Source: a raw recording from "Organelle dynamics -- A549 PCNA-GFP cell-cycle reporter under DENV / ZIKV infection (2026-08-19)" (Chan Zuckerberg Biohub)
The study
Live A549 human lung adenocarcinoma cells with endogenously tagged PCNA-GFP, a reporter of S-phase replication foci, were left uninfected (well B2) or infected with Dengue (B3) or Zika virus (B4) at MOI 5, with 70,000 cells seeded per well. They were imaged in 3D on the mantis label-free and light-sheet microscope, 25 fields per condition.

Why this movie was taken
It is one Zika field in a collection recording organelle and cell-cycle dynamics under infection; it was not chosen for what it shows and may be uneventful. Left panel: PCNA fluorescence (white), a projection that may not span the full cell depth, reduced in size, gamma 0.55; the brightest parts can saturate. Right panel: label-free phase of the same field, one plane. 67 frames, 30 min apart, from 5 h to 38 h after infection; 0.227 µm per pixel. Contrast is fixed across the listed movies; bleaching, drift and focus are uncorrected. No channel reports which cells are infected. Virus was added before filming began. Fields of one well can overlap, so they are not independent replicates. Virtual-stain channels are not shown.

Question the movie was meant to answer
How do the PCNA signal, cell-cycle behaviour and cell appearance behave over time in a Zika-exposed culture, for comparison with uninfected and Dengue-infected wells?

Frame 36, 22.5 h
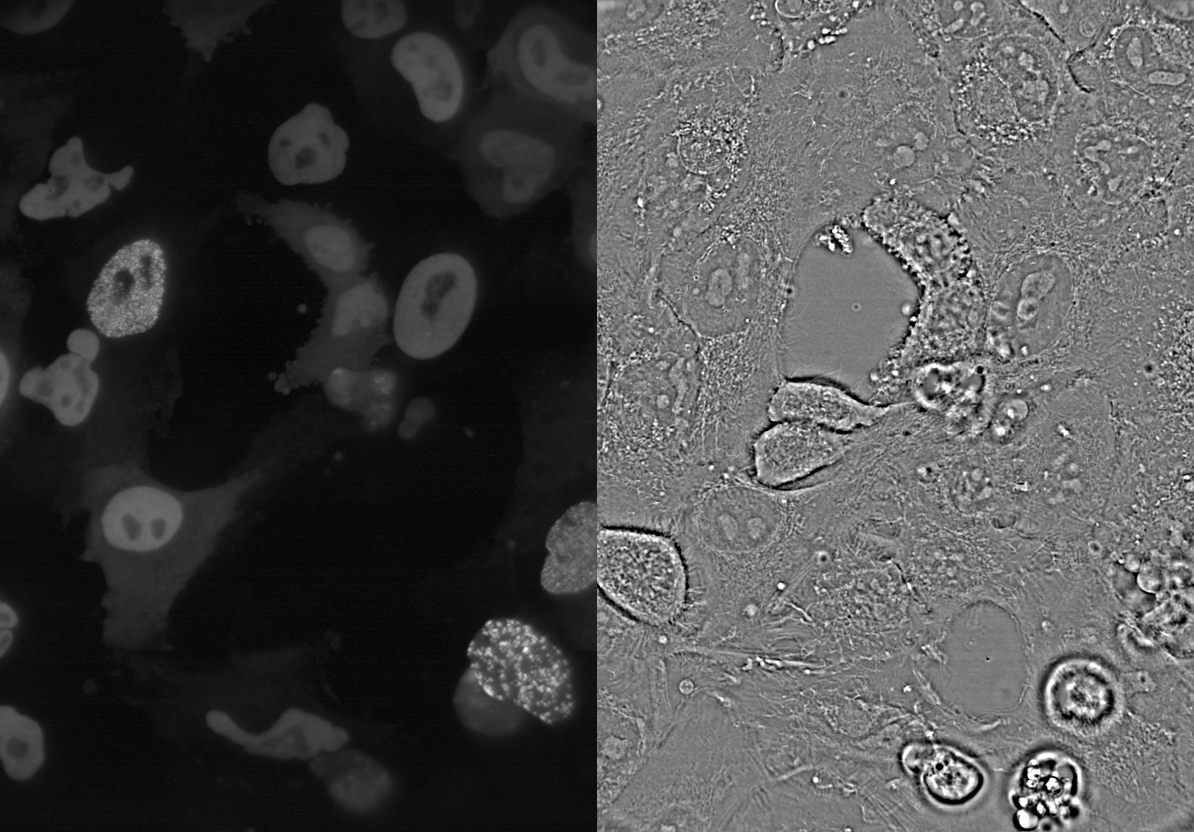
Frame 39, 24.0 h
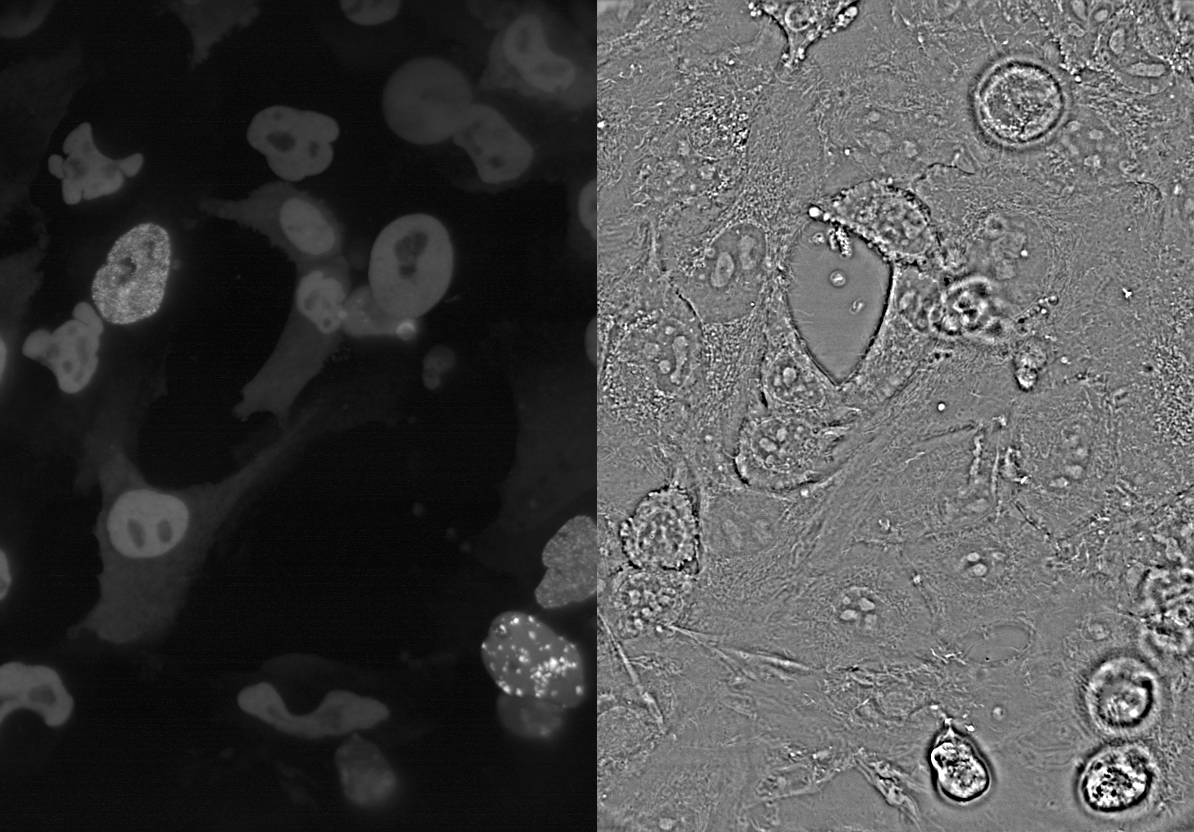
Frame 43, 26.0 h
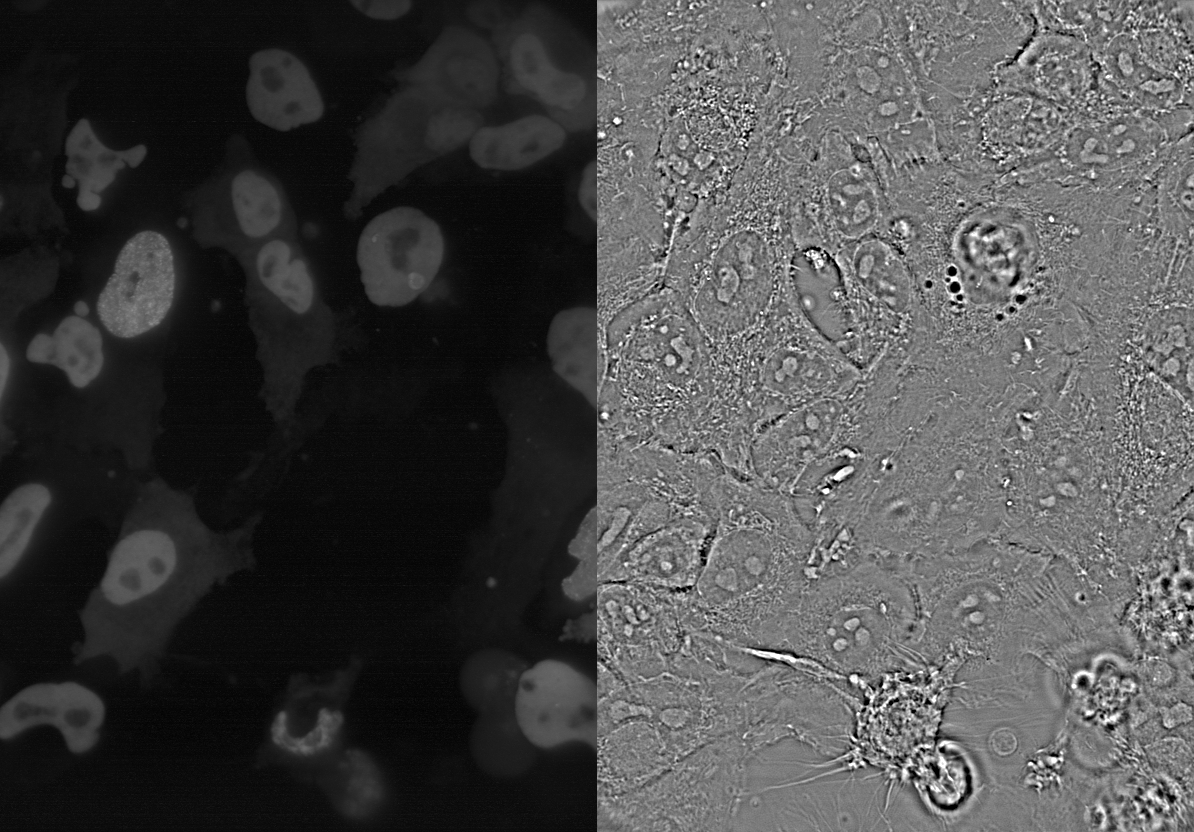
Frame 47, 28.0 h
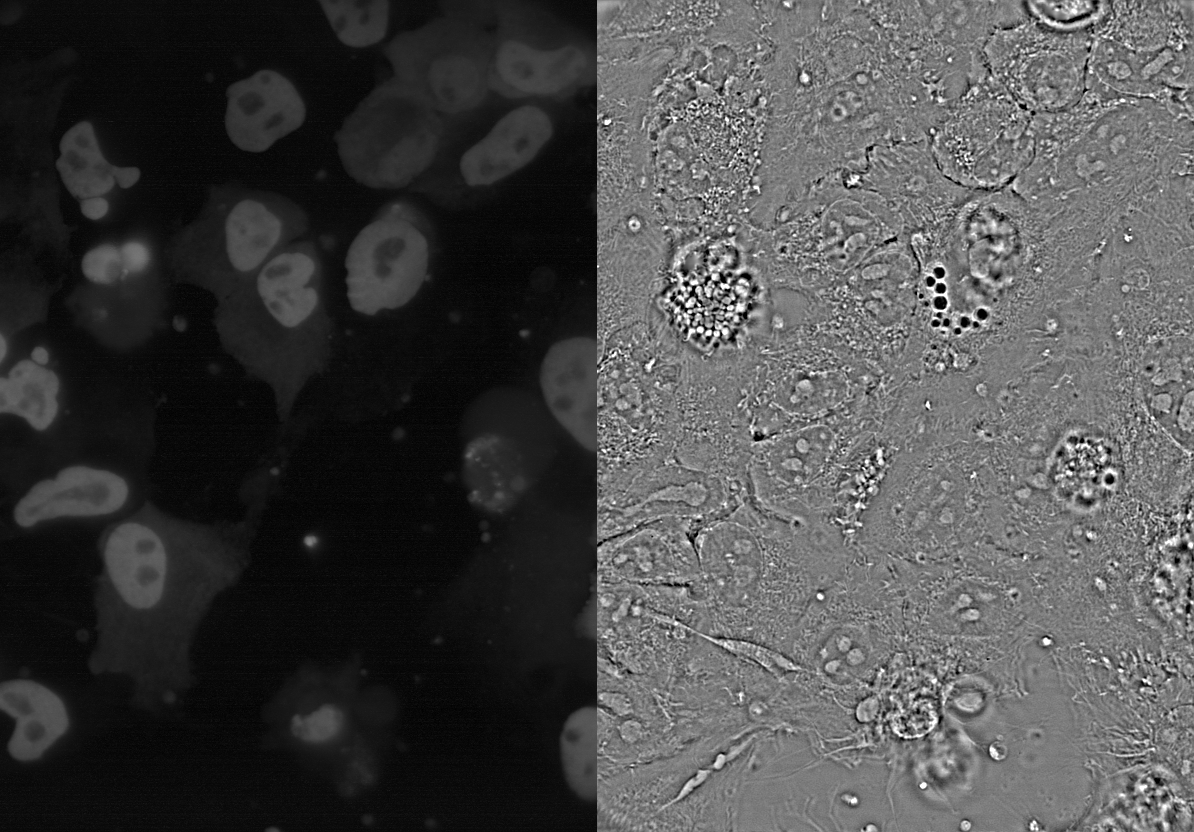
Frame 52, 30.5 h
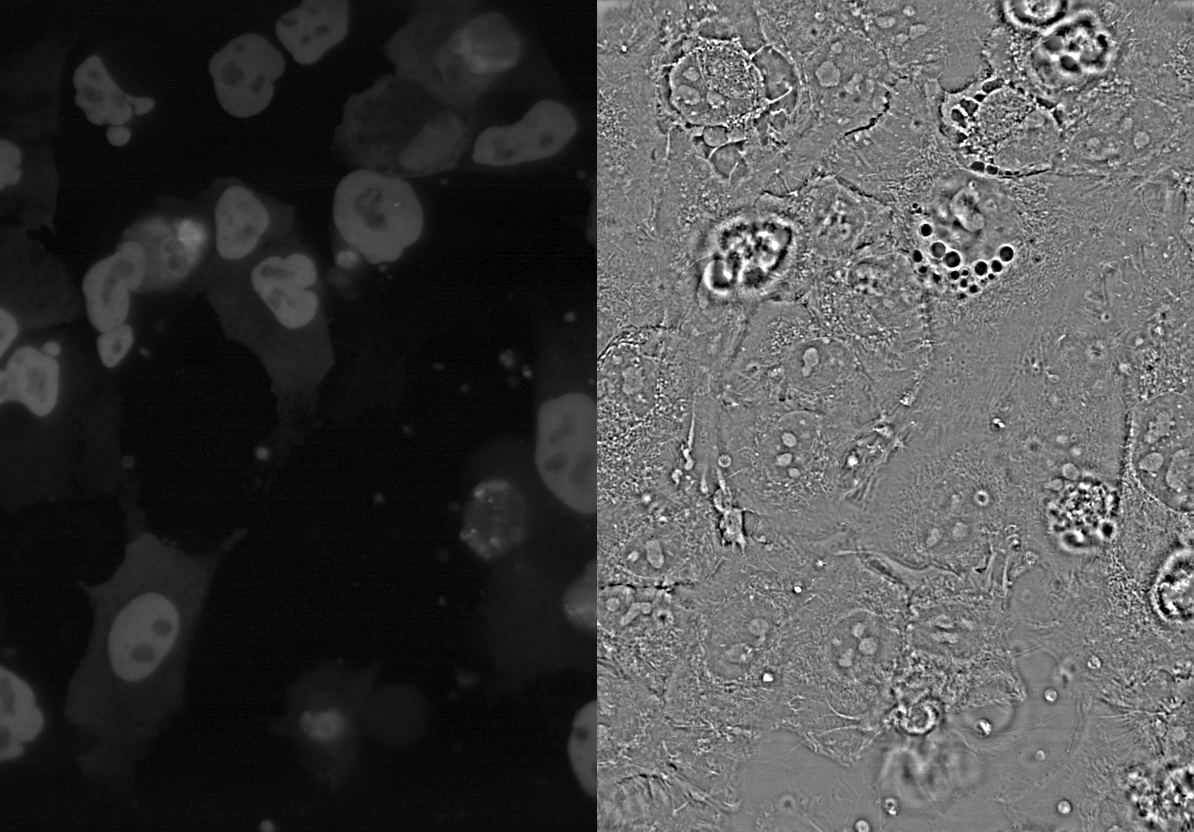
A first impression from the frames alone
A surviving carcinoma cell may engulf and clear an apoptotic neighbour. Seen: the corpse of the cell that fragmented at 17.5-18.5 h moves next to the oval cell. By about 24.5 h its granular, refractile body in phase coincides with the oval nucleus. PCNA-containing bodies, one ring-like, lie on that nucleus's rim at 25.5-27.5 h, and the nucleus becomes scalloped and indented around 28 h. The body stays with the cell, shrinks, and is no longer distinct by about 32 h, while round dark vacuoles enlarge in an arc beside it and then partly regress. The host nucleus stays intact to 38 h. Known: epithelial cells can engulf apoptotic neighbours. Inference: the vacuoles could be partly phagocytic or endolysosomal, which would offer a non-viral explanation for swelling that the notes linked to Zika, and would be a possible route of virus transfer. A corpse merely resting on top, then detaching, is the main alternative.

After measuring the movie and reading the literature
Vacuoles came before contact with a dead neighbour
In one living cell, bubble-like vacuoles were already present about six hours before its neighbour died, so they did not start from eating it; the dead remains then clung near the cell's nucleus for hours, and the film cannot tell whether they were inside or outside.

The test that would decide whether this corpse was eaten, its depth relative to the host membrane, cannot be run on these files. What follows concerns one corpse and one host cell.

Seen: between 17.0 and 18.5 h a cell with S-phase-like PCNA texture blebbed and broke into fluorescent bodies. Its remains reached a neighbour with a smooth oval nucleus at 23-24 h and overlapped that nucleus from 24.5 h; ring-like PCNA bodies crossed the nuclear outline. The nucleus became notched and survived to 38 h. That part of the first report is right.

The vacuoles came first. They lie beside the same nucleus by 11.5 h, six hours before the neighbour died. This is the firmest result, 1 of 1 host cell, and it rules out the corpse as their origin. Against a complete separation, their area was 12-20 square micrometres before contact and reached 85-93 afterwards, then fell to about 30, so contact may have added to growth. Round dark blobs were more frequent late in 4 of 4 virus fields than in 2 of 2 uninfected ones; with one well per condition and possible overlap, a viral cause is untested.

The corpse was not seen to shrink in place. A ring-like body shifted from below the nucleus to its right, then to its lower left, while the vacuole centroid moved little over the same hours, though it drifted later. The nucleus kept a smooth outline when the corpse first lay across it. At 32 h the lower-left body vanished and a hazy body with a bright spot appeared on the opposite rim, lasting for hours. That these are one corpse is inferred across a 30-minute gap. Against this reading, the granular texture over the nucleus did fade, and a phagosome can also move. I put riding outside at about 60%, partial uptake at 15%, whole engulfment at 10%.

In one uninfected field a corpse stayed on or against living cells for hours, through a division, without large vacuoles in the host. One Zika field shows an ambiguous small body that might be an engulfed fragment.

Projection and excerpting matter: the fluorescence projection makes an object above or below a nucleus look coincident with it, and may omit depths; the single phase plane makes a rising object fade. Both could produce the apparent engulfment and clearance. They do not produce the early vacuoles or the lateral shifts. Gamma and bleaching do not affect positions.

Epithelial uptake of dead cells is known (PMC7448217, opened); Zika vacuoles are reported in other cell types (summaries only). Virus transfer is not shown.

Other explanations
1. Whole-corpse engulfment and clearance: about 10%. For: long overlap, co-movement, fading texture. Against: large shifts, no indentation at overlap, probable reappearance at frames 55-67.
2. Partial uptake of small fragments, main corpse outside: about 15%. For: small PCNA bodies cross the nuclear footprint and fade. Against: no z data; they can equally be bodies on the corpse.
3. Corpse lost or detached at about frame 55, and the later body is another corpse or part of the vacuolated neighbour that collapses at frame 58: about 15%. Against: it appears as the other vanishes, before the collapse, and the neighbour's nucleus stays separate. Clearance is not shown in this case either.
Separately, and compatible with any of these: contact accelerated growth of existing vacuoles, about 25%. For: area 12-20 um2 before contact, 85-93 after. Against: one cell, contaminated counts, and a control host with a corpse had no large vacuoles by eye.
4. Projection and focus: see full report; explains apparent overlap and possibly the fading, not the lateral shifts or the early vacuoles.

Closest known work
Nearest paper opened: PMC7448217 (passages only): primary airway epithelial cells ingest apoptotic cells, suppressed by VEGF. Same: epithelial uptake of dead cells. Differs: uptake was assayed there and there was no virus; here uptake is not shown. Left as new: nothing established; only an n = 1 timing record of vacuoles before corpse contact.
Not opened, search summaries only: PMC5712531, non-professional phagocytes including epithelial cells engulf apoptotic cells. PMC10837083, epithelial cells take up Salmonella-infected neighbours. PMC9555206, Zika-induced vacuoles called a signature of paraptosis in neural progenitors. PMC7697661, cytoplasmic vacuoles in Zika-infected neural progenitors. PMC12282190, apoptotic-body-mediated transfer of African swine fever virus in macrophages; this movie has no evidence of virus transfer.
PMC5470047 was tried but is not in the open collection.

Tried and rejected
Phase-texture energy as corpse area: saturated and captured neighbours. Notch direction against vacuole direction: inconclusive, r -0.51 to 0.89. Automatic nuclear areas at frames 37-40, 50, 51, 53 and 57-65 unreliable in one or both tracks because masks merge. Repeated frames: none, every consecutive pair differs. The vacuole count finds round dark blobs, not verified vacuoles, and misses polygonal ones. Not run: z position, nuclear rotation, full counts of corpses and hosts, tracing the upper-left cell for earlier corpse contact.

